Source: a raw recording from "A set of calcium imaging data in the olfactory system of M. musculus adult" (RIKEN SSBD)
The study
The authors use in vivo two-photon GCaMP imaging in adult mice, from sensory neurons in the nose to mitral/tufted (M/T) cells in the olfactory bulb, to compare activity during nasal airflow (natural breathing, artificial sniffing or continuous flow) and during odors at several dilutions.

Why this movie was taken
It is one of a series pairing two odors (guaiacol, acetophenone) with periodic or continuous airflow. This trial is labelled guaiacol 1:1000, periodic airflow, one artificial sniff per 0.6 s. The structures are M/T cells, inferred to be dendrites in glomeruli; GCaMP variant not recorded. Both panels show the same 509 x 24 µm strip, 0.66 µm per displayed pixel (enlarged 3x). Top: fluorescence (gray, lightly smoothed). Bottom: dF/F against the mean of 47-52 s, blurred by 4 µm: black no change, red +30%, yellow +80%, white +150% or more, blue -25%, cyan -50%. 207 frames, 0.106 s apart, each the mean of 3 scans, cover 47.0 to 68.8 s of a 76 s recording. Odor times are not recorded; onset near 54 s is inferred from other trials' signals. No motion or bleaching correction; detector offset not subtracted.

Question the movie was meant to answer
Does M/T cell fluorescence change with odor or with each sniff, and if so where along the strip, when and in which direction?

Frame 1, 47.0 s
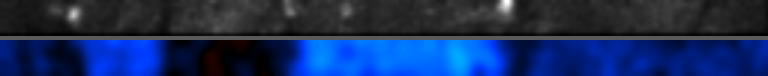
Mitral and tufted cells, the olfactory bulb's output neurons, send apical dendrites into glomeruli, where they receive glutamate from sensory axons that mostly share one odorant receptor. Periglomerular and short-axon cells shape that input with inhibition. Spiking and synaptic drive let calcium into the dendrites, and GCaMP reports it, smoothed over a few hundred milliseconds or so. In other work, airflow alone can drive some glomeruli, probably because sensory neurons are mechanosensitive, so one sniff every 0.6 s may pace these dendrites before any odor. The trial then asks whether guaiacol adds to, suppresses or re-times that rhythm.

The strip is now in the presumed pre-odor period, and its dendrites are not uniformly at rest. Calcium signal is well below its own 47-52 s average along a central stretch of roughly 140 µm, falling about 25-40%, and less deeply along a shorter stretch of about 50 µm. Between them, tissue sits near its average, and the far third is only slightly low. These sharp-edged blocks are about glomerulus-sized, suggesting units with separate inputs. The low blocks may be in a trough between sniffs, but slow drift or tissue motion could also do this; one frame cannot decide. The few compact bright spots are probably strongly labelled processes or cell bodies, since brightness alone does not show activity.

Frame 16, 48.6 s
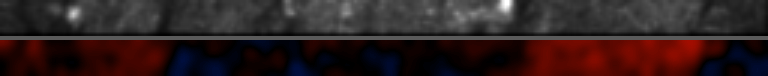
The mitral and tufted dendrites are cycling with a rhythm that fits the artificial sniff, before the presumed odor. In the central block, calcium swings from about 30% below its average to about 35% above, peaking near 47.2, 47.8 and 48.4 s, one 0.6 s sniff apart; by 48.6 s it is back near average. So the low blocks at 47.0 s were troughs, not slow drift.

The units do not share one phase. The shorter block largely follows the central one, but the tissue between them dips slightly when they peak and rises by about 10% at 47.5 s as they fall. Part of the far third stays raised at 48.1 and 48.6 s, after the central block has dropped. Bright landmarks hold position while neighbors move oppositely, so simple tissue motion is unlikely.

Airflow probably drives these glomeruli through mechanosensitive sensory neurons, with input latency and periglomerular inhibition setting each one's timing. In companion trials with continuous airflow these units show almost no such rhythm, so it needs airflow pulses. Trace odor in the pulsed air remains possible.

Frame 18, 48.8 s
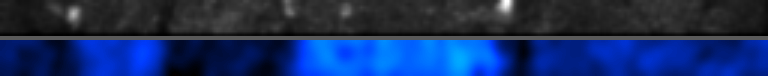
The mitral and tufted dendrites are all in the falling phase of the sniff cycle, and the central block reaches a trough about as deep as at 47.0 s. Its calcium goes from near average to about 20-25% below within one frame, then to about 35-40% below by 48.8 s. That is 1.8 s after the first trough, or three 0.6 s sniffs, which strengthens the case for airflow pacing.

The shorter block drops from slightly raised to roughly 25% below. The far third runs about a frame late, passing its average at 48.7 s and ending about 15% low, while the tissue in between barely dips. Compact landmarks stay put and bright, so a focus shift is unlikely.

Probably sensory input wanes between sniffs, spiking drops, and pumps and exchangers clear dendritic calcium. Periglomerular inhibition may hasten this, but because zero is the cycle's own average, a negative value need not mean suppression below rest.

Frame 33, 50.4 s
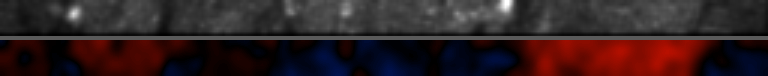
The mitral and tufted dendrites keep cycling with the sniff, and this stretch shows how strictly their timing divides by unit. The central block is low at 48.8, 49.3 and 49.9 s and raised at 49.1, 49.5 and 50.2 s, when it reaches about 33% above average, so it follows the roughly 0.6 s airflow period. Its peaks are nearly equal, about 32-34%, so each sniff delivers much the same drive.

The far third is really two units. Its larger block, about 120 µm, is still low at 49.5 and 50.2 s while the center is up, then rises by 50.4 s as the center falls, a lag of about 0.1 s. The end segment trails the center by only about 0.04 s, with a sharp boundary. The tissue between the center and shorter block rises at 49.9 s during the central trough.

Such repeated offsets probably reflect receptor-specific input latency plus local inhibition. In other work, the onset of glutamate release onto these dendrites also varies by tens of milliseconds between glomeruli [PMC8059884]. Nothing here suggests odor has arrived.

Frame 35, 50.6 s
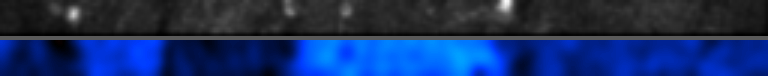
The mitral and tufted dendrites empty into another trough between sniffs, 1.8 s (three airflow cycles) after the one at 48.8 s and equally deep. The center has already dipped just below its average at 50.4 s, then plunges to about 22% below at 50.5 s and 33% below by 50.6 s. The larger far block falls from about 17% above to average, then to roughly 15% below, trailing the center by about a tenth of a second.

The shorter block is still slightly raised when the center has turned negative, so it trails by about 0.05 s rather than simply following it, and the end segment has a similar small lag. The tissue between center and shorter block barely dips.

The same order of decline each time suggests fixed differences in when each unit's sensory drive ends, probably followed by quick calcium extrusion. Uniform defocus would not stagger the units this way. There is still no sign of odor.

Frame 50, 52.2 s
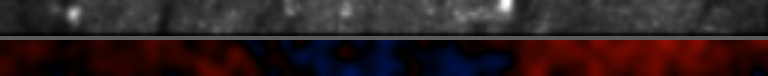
The mitral and tufted dendrites remain locked to the airflow, filling and emptying with calcium within a single sniff. The center goes from its trough to about 32% above average by 50.8 s, is nearly 30% low at 51.1-51.2 s, and is up again at 51.4 s and at 52.0 s, one peak per 0.6 s sniff. So a fast burst of input, then quick extrusion, probably fits better than sustained firing.

The larger far block reaches its low, about 19% below, at 51.9 s, when the center is already refilling from its own low at 51.8 s. By 52.2 s that block is up while the center is slightly below average. The tissue between center and shorter block dips by about 10% around the first two central peaks and rises by about 14% at 51.7 s. Lateral inhibition followed by release could do this, but so could later sensory input. Unchanged central peak heights give no sign of odor.

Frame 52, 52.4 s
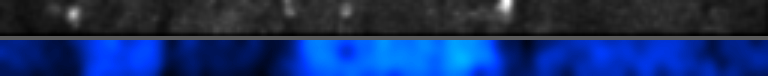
The mitral and tufted dendrites drain into another inter-sniff trough, 1.8 s, or three airflow cycles, after the one at 50.6 s. The center falls from slightly below average to about 21% low in one frame, then to about 33% low by 52.4 s, much as before. The shorter block and the larger far block start raised and fall later, to about 24% and 19% below, while the tissue between center and shorter block slips only from slightly above to about 8% below average. Repeated depth and order suggest a stable airflow-driven rhythm, with no sign yet of odor adding drive or suppression.

A compact bright spot inside the central block loses clearly less of its signal than the dendrites around it. It is probably a cell body or process with weaker sniff-coupled calcium, or one carrying much calcium-independent fluorescence. Its relative steadiness argues against a general loss of focus and fits fading sensory drive with rapid calcium extrusion, though inhibition may also contribute.

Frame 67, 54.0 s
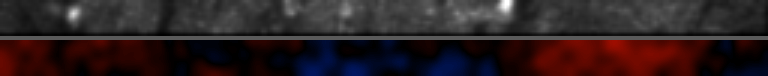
The mitral and tufted dendrites stay locked to the airflow up to the presumed odor time, with no visible added response. The center is high at 53.1 s, about 17% low at 53.5 s and roughly 34% above average at 53.8 s, within its earlier range. At 54.0 s it has slipped just below average while the larger far block is about 12% up, the same arrangement as at 52.2 s, three sniffs earlier.

The units seem to fill in sequence. The far block outlasts the center, and the tissue between center and shorter block rises later, about 10% up at 53.5 s, when the far block is already fading. At 52.7 s all units are raised together, so that tissue is not a strict mirror of the center. This favors staggered sensory input over simple reciprocal inhibition, though inhibition could still set the delays. Odor may not yet have reached the epithelium or engaged these receptors.

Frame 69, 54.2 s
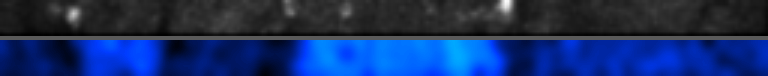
The mitral and tufted dendrites drain into the same inter-sniff trough at about the presumed odor time, showing no clear added drive or suppression. The center goes from just below average to about 23% low in one frame, then 33% low by 54.2 s. The shorter block ends about 23% low, the larger far block about 17%, and the tissue between center and shorter block dips by about 9%. This matches 52.4 s, three sniffs earlier and at nearly the same sampled phase, so sustained odor drive should have made the trough shallower.

The far block, about 12% raised at the start, begins to fall only here, whereas the center had been falling since about 53.8 s. So both its peak and its decline come about a tenth of a second late, which fits a unit whose sensory drive starts and ends later. The center sheds more than half of its swing in about 0.2 s, faster than the few hundred milliseconds of GCaMP smoothing I first suggested. Guaiacol has probably not yet reached these units' receptors, or does not engage them.

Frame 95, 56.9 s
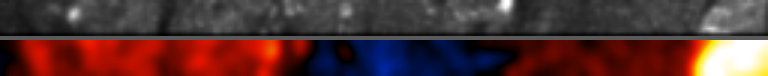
The odor response has now begun. At 54.8 s, within one 0.1 s frame, the mitral and tufted dendrites of the end segment jump from below average to about 145% above, then off the top of the scale, and their curved processes stand out. Its sharp border and the steady landmarks point to one glomerulus whose receptor probably binds guaiacol well. Sniffing still shapes the response: it drops to about 80% at 56.0 and 56.5 s, then climbs again, so drive or calcium clearance never fully resets between sniffs.

The tissue between the center and the shorter block answers with one strong burst, over 100% above average at 54.9 s, but reaches only about 40, 33 and 24% on the next three sniffs and dips below average between them. Rapid receptor adaptation or recruited inhibition could explain that. The shorter block peaks at about 40% on the first two sniffs and 30% by the fourth, while the segment beyond it rises with every sniff, to about 30%. The larger far block first loses its usual peaks, staying below average until 55.7 s.

The center keeps its rhythm, with a weak second odor sniff (about 20%) and over 40% by 56.7 s. That need not be airflow alone: in a companion continuous-airflow trial, which lacks the resting rhythm, pulsed guaiacol drives this same center strongly.

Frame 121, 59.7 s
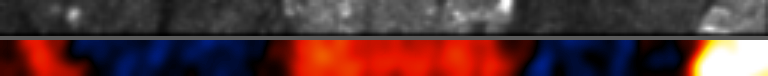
The end glomerulus keeps its guaiacol response while its mitral and tufted dendrites still follow each sniff, but the response is slowly shrinking. Its peaks stay near or above 150%, yet the floor between sniffs falls from about 80% at 56.5 s to 60% at 57.2-58.3 s and under 50% at 59.0 and 59.6 s, and peak fluorescence slips by several percent. Sensory adaptation probably lets more calcium clear before each sniff; growing inhibition is an alternative.

The tissue between the center and shorter block has settled at about 17-23% per sniff, against over 100% on the first, and dips about 15% below average between them. The shorter block declines more gently, to below 20%, while the segment beyond it holds near 30%, so adaptation differs by unit. A compact process at the center's border, barely moved by airflow before odor, rises to about 70% at 58.7 s.

The center cycles between about +40% and -33%, slightly above its pre-odor peaks. The larger far block, however, is about 7% up at the center's 58.3 s trough, where it used to be about 15% low, and it now peaks about 0.2 s after the center instead of 0.1 s. Odor has probably delayed its sniff response or added weak drive; shifted inhibition is another possibility.

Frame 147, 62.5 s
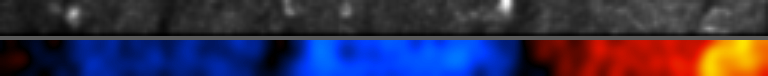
The central mitral and tufted dendrites fill on two more sniffs, to about 35% above average at 59.8 s and 43% at 60.3 s, and then stop refilling. They drain from 60.7 s to 45-47% below by 61.2-61.5 s, beneath every earlier trough, showing that those troughs still held some activity-dependent calcium. Refilling restarts weakly: the next sniff lifts them only to about 21% below at 61.6 s, the following one to 14% above at 62.2 s.

The end glomerulus loses drive at the same moment. It falls from over 150% at 60.4 s to about 27% at 61.0 s and reaches only 61% on the sniff the center skips, then 139% at 61.6 s and 115% at 62.2 s. Airflow itself has not paused, because on that same sniff the shorter block, the segment beyond it and the larger far block all peak near 61.1-61.2 s. The far block even doubles its peaks, to about 29%, while the tissue between center and shorter block stays below average.

After about ten odor sniffs, guaiacol has probably just ended. Receptors adapted to it may fail to pass on the airflow drive, or post-odor inhibition may silence the center; in other work such suppression usually came with reduced glutamate input [PMC8059884]. A repeat trial shows the same pause, and steady landmarks argue against defocus.

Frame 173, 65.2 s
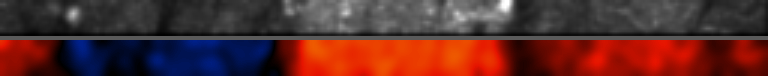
The central mitral and tufted dendrites recover their refilling over a few sniffs, so the failure near 61 s was temporary. Successive peaks reach about 19, 30, 29, 35 and 38% above average from 62.8 to 65.2 s, and the troughs ease from nearly 40% below to about 34%, the pre-odor range. Such a graded return fits sensory neurons regaining airflow drive, or inhibition wearing off.

The end glomerulus gives up its guaiacol response sniff by sniff: its peaks fall from about 79% at 62.9 s to 52, 28, 18 and 15%, and its troughs sink just below average by 64.9 s. The decline over several sniffs suggests that lingering odor is clearing or receptor signaling is winding down, leaving an airflow response of pre-odor size.

Aftereffects differ by unit. The shorter block still follows each sniff but never exceeds average, and the tissue beside it stays almost entirely below, which lingering inhibition or sensory adaptation could explain. The larger far block never drops below average, cycling between about 3 and 27% up. It shows a similar rise after guaiacol under continuous airflow, so this probably follows the odor rather than the airflow rhythm; weak residual drive or reduced inhibition may persist there.

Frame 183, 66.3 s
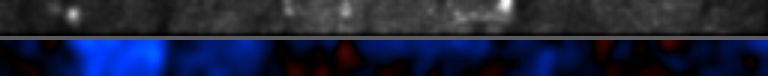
The mitral and tufted dendrites have largely regained their staggered airflow rhythm, although guaiacol's aftereffects persist in some units. The center falls from about 38% above average to 28% below by 65.5 s, refills to about 35% above by 65.8 s, drains to about 31% below near 66.1 s and is back near average at 66.3 s. Peaks and troughs stay within the pre-odor range, so the suppression there has lifted. The larger far block again outlasts the center, still about 20% up at 65.4 s. It slips slightly below average by 66.3 s, suggesting its residual drive or disinhibition is fading.

The shorter block still follows the sniffs but from a lowered baseline, cycling from about 5% to 28% below average. The tissue beside it only approaches average as the center empties. Neighboring units recover across sharp borders, so bleaching or defocus is unlikely. Lingering receptor adaptation probably weakens these glomeruli's airflow drive, or local inhibition persists; calcium imaging alone cannot separate these.

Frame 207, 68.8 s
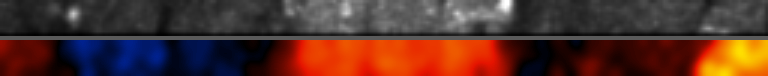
The central mitral and tufted dendrites have regained their full airflow swing, filling to about 35-42% above average on each sniff and emptying to about 30% below, as before odor. Both signs of the change recur in place, beside steady landmarks.

The end glomerulus now gives growing airflow responses. Its peaks reach about 37% at 66.5 s, 40% at 67.1 s and then 62-68% at 67.6-68.8 s, against at most 20% before odor, yet it returns to about average between sniffs. It peaks slightly after the center, so it is still raised at 68.4 s when the center is near average. The enhancement is therefore of each sniff's drive, not a steady calcium load. Receptors or circuits recovering from odor could overshoot. A repeat trial shows the same growth and a continuous-airflow trial does not, which makes lingering guaiacol less likely than a boosted airflow response.

The larger far block dips below average in its troughs, so its residual drive has faded. The shorter block never exceeds average, suggesting persistent adaptation or inhibition. Guaiacol thus left unit-specific aftereffects on a surviving sniff rhythm.

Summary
Mitral and tufted dendrites gather sensory input within glomeruli, and GCaMP reports the calcium that this input and spiking let in. From 47.0 to 54.7 s, before visible odor drive, dendrites along the strip filled and emptied with each 0.6 s artificial sniff. The central block swung about a third below and above its average, while the larger far block trailed it by about 0.1 s. Mechanosensory drive is the probable cause, with latency and inhibition setting each unit's timing; companion continuous-airflow trials lack this rhythm.

At 54.8 s the end segment, probably one glomerulus, rose past 150% within about 0.2 s and kept a slowly shrinking, sniff-modulated response for about ten sniffs, to 60.5 s. The tissue between center and shorter block gave one burst of over 100%, then adapted to about 20% per sniff; the shorter block declined from 40% to below 20%. The center kept cycling until 60.5 s, failed to refill on the next sniff, fell to 45-47% below at 61.2-61.5 s, and recovered over several sniffs to its pre-odor peaks by 64.6 s. The end segment's peaks faded to about 15% by 65 s, then grew to 62-68% per sniff by 67.6-68.8 s. The shorter block remained low.

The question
The movie largely answers it. Sniff coupling is clear: central dendrites reverse sign every 0.6 s, and units keep fixed lags. Added calcium with odor is also clear, lasting in the end segment and brief in the tissue beside the center. Decreases occur too: the center dropped below all its earlier troughs just after 60.5 s, while neighboring units still followed the sniff. A repeat trial with the same label shows the same burst, pause and late growth, so these are not chance. Unrecorded odor times and no guaiacol-free control leave attribution to guaiacol inferential. The un-subtracted offset and average-based zero make percentages unreliable as absolute activity, and the display clips above 150% and below -50%.

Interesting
1. The larger far block lagged the center by about 0.1 s with airflow alone but about 0.2 s during odor, then returned, identically in the repeat trial. This could reflect slower odor-driven input or shifted inhibition. I am confident of the offsets, not the cause. Imaging sensory axons and M/T dendrites together, then blocking inhibition locally, would separate them.

2. The center kept its rhythm during odor, then missed a sniff when odor probably ended, while the far block's peaks doubled. Pulsed guaiacol drives the center strongly under continuous airflow, so odor may have taken over from the airflow drive, leaving adapted receptors when it stopped; post-odor inhibition could do the same. I am confident of the pause, less so of its cause. Logged valve and airflow signals, blank-odor controls and GABA-receptor blockers would test this.

3. The end segment's airflow response grew to about three times its pre-odor peak, while the shorter block stayed low. Because it reset between sniffs and did not appear under continuous airflow, enhanced airflow sensitivity is more likely than lingering odor. My confidence in the difference is high and in any mechanism low. Longer recordings with a photoionization detector and sensory-axon imaging would help.

